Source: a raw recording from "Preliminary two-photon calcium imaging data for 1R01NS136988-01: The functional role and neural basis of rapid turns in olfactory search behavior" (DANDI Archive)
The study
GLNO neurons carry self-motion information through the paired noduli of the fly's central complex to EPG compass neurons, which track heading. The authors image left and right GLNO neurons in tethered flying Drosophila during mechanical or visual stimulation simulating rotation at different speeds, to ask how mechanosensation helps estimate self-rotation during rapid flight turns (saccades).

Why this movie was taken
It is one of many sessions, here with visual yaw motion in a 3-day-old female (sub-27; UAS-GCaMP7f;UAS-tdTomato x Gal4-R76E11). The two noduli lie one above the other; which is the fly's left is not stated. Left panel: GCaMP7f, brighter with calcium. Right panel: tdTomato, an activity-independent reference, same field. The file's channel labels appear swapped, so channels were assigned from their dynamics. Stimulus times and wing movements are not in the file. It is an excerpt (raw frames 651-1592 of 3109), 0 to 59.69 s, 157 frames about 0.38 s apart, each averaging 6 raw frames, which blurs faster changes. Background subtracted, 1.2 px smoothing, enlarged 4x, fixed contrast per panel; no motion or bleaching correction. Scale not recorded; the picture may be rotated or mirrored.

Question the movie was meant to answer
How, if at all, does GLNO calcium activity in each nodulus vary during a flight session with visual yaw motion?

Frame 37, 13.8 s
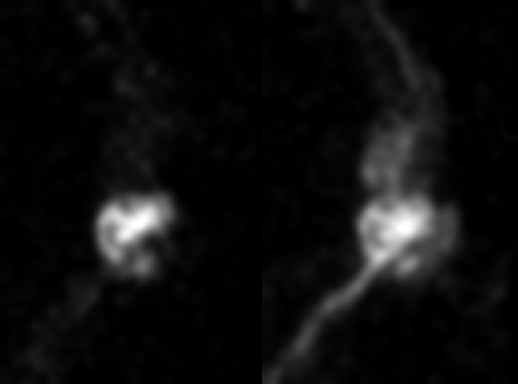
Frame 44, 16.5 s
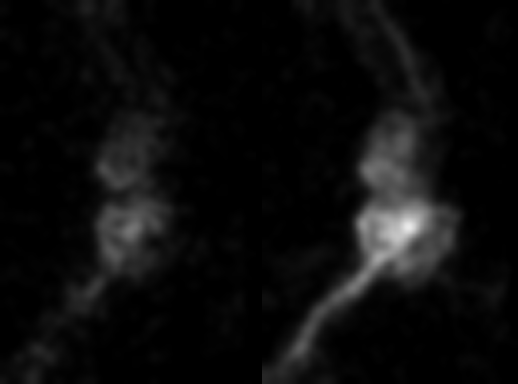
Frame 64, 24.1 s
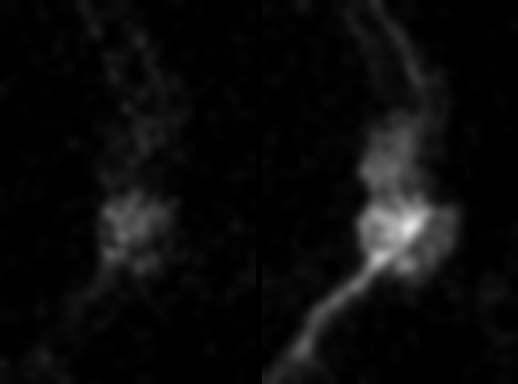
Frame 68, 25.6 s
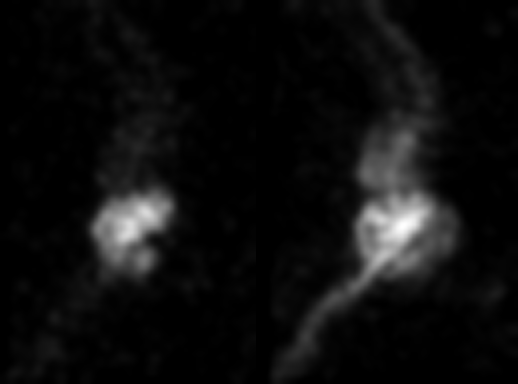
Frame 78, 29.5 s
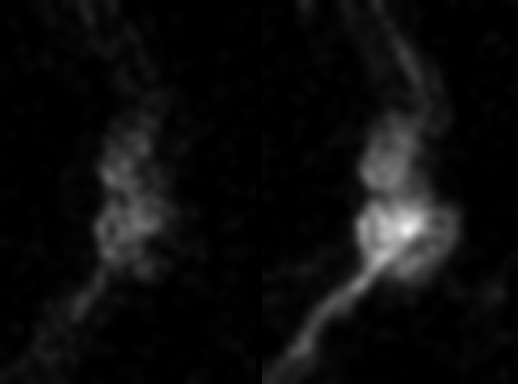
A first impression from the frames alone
The two directions of swap take different paths: both noduli are dim just before many lower surges, but both are fairly bright as surges end. Seen: just before or at several lower onsets both arbors are weak (13.4, 25.3, 30.6, 47.4 s; notes also 35.2 and 50.5 s). At offsets the two traces cross while both are clearly lit (9.9, 16.5, 49.0 s, less so 29.5 and 32.9 s). Established: calcium indicators rise faster than they decay, which alone should give bright crossings in both directions. Inference: the dim crossings mean upper drive is withdrawn before lower drive arrives, so a turn signal to the lower side may start with a low-activity gap. That gap could be visual motion slowing through zero, a preparatory suppression tied to a voluntary turn, or an expansive tuning curve with little output near zero rotation. Crossed inhibition from a lower side that is still quiet cannot explain the early loss. The order is not universal: at 58.5 s both sides change together.

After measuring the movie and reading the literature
Turn-signal handovers show no repeatable directional difference
When activity passes between a fly's two noduli, both are often partly dim at the handover (68 of 97 handovers in six clips), but the claimed difference between the two directions is a weak trend in one clip that five others did not repeat.

The decisive tests, raw-rate traces aligned to visual motion and wing strokes, could not be run, so no cause is shown here.

GLNO neurons carry rotation signals into the noduli, where they contact the P-EN neurons that shift the fly's compass. In this clip the two noduli take turns (r=-0.84). The first reader proposed that upper-to-lower handovers pass through a dim gap while the reverse pass through a bright overlap, perhaps because upper drive is withdrawn before a lower-side turn.

The named frames look as described, although the upper nodulus has a grey level about 2.4 times lower and at 25.3 and 30.6 s is still at half its own range. With each side scaled to its own range, 9 of 9 upper-to-lower swaps cross below half, against 6 of 9 in reverse. Minimum summed activity is 0.60 against 0.78, p=0.07. This survives removing any swap and simple deconvolution (p=0.04-0.07), but the fall-to-rise delay does not differ.

None of five other movies shows a clear directional difference. Two lean weakly the same way and three the opposite. Their mean is -0.01 (CI -0.14 to 0.12) against 0.18 here; single movies are underpowered, and the same fly's two sessions combined still allow an effect (+0.11, CI -0.04 to 0.25). A reverse swap at 41.5 s is deep, and three dim spells are not followed by a lower surge. A gap therefore does not by itself announce a lower-side turn.

What remains is that many handovers are partly dim in either direction: 37 of 49 one way and 31 of 48 the other, over six movies of five flies. One fly is an exception, with a mean crossing of 0.50. Simulated linear antiphase gives half below and rectified opponents give all below; the data lie between. A convex indicator response does the same as rectification, so weak output near zero rotation is inference only. Frame averaging changes neither crossing level nor direction in simulation, but hides brief offsets, and the short excerpt could by chance have produced the trend.

No source paper was found. The nearest known result opened is PMC5440168: downstream P-EN neurons have mirror-image tuning with a roughly constant sum in walking flies. I found no report of direction-dependent GLNO swaps. I judge the directional claim most likely sampling scatter, or steering particular to this clip.

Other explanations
1. Different stimulus or steering time courses in the two directions in this clip (about 12%): a real clip-specific difference without circuit asymmetry. Untested; needs stimulus and wing records.
2. Unequal decay of the two noduli's signals (about 4%): 0.2 v 0.45 s would create a level difference of 0.13-0.19. Against: fastest decays are similar, upper 0.48-0.62 s, lower 0.42-0.53 s, measured in averaged frames, so a smaller inequality is not excluded.
3. Withdrawal of upper drive before lower-side turns (about 4%): against, no directional lag difference, 0 of 5 repeats, three dim spells not followed by a lower surge, one deep reverse swap. For: the main-clip trend survives deconvolution.
4. Static convex indicator nonlinearity: lowers crossings in both directions but gives no directional difference. It competes with rectified tuning for the shared dip; not separated.
5. Display: unequal grey levels exaggerate how dim the upper side looks; affects the eye's impression, not the scaled traces.

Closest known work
Nearest: PMC5440168 (opened passages). P-EN calcium in the paired noduli and P-EN spiking track turns with mirror-symmetric tuning, half-maximal near 0 deg/s, so the summed left and right activity is roughly constant in walking flies. Same: opponent left/right nodulus signals. Different: downstream cell type, walking; summed GLNO calcium here dips at most handovers. No swap-direction comparison in the passages read. Captions suggest Fig. 2 plots the noduli and Fig. 4 supplement 1F a simulated sum; figures not seen. Left as new: nothing established on swap direction; only an uncalibrated GLNO dip.
PMC9477501 (opened passages): connectome; GLNO provide nodulus input to PEN neurons. Anatomy only.
PMC6283239 (opened passages): R76E11 labels the gall/LAL-to-NO1 neuron. Anatomy only.
PMC10175609 (opened passages): locust CL2 neurons of the noduli excited by one turn direction, inhibited by the other; no GLNO imaging.
PMC8356802: tried, not in the open collection.

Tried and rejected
Thresholds 0.2, 0.4, 0.6, a wider range, two deconvolution constants and fall/rise lag gave no robust directional effect. Last frame before the rise, lower onsets v upper onsets, summed activity: main 0.62 v 0.80 (as claimed), same-fly 0.61 v 0.64 (same sign, tiny), and the opposite sign in the other four movies (0.75 v 0.67, 0.81 v 0.62, 0.73 v 0.63, 0.85 v 0.64). Cross-correlation peaks at zero lag in all six.
Processing: in simulation, averaging 6 frames leaves the crossing level unchanged (linear 0.50 v 0.50, rectified 0.33 v 0.32) and makes no directional bias with equal kinetics. It does hide offsets shorter than about 0.4 s. Single-plane imaging could mix GLNO branches or miss parts of each nodulus; untested. The excerpt holds 942 of 3109 raw frames, so this 9-by-9 swap sample could itself have produced the trend. Drift and saturation are small.

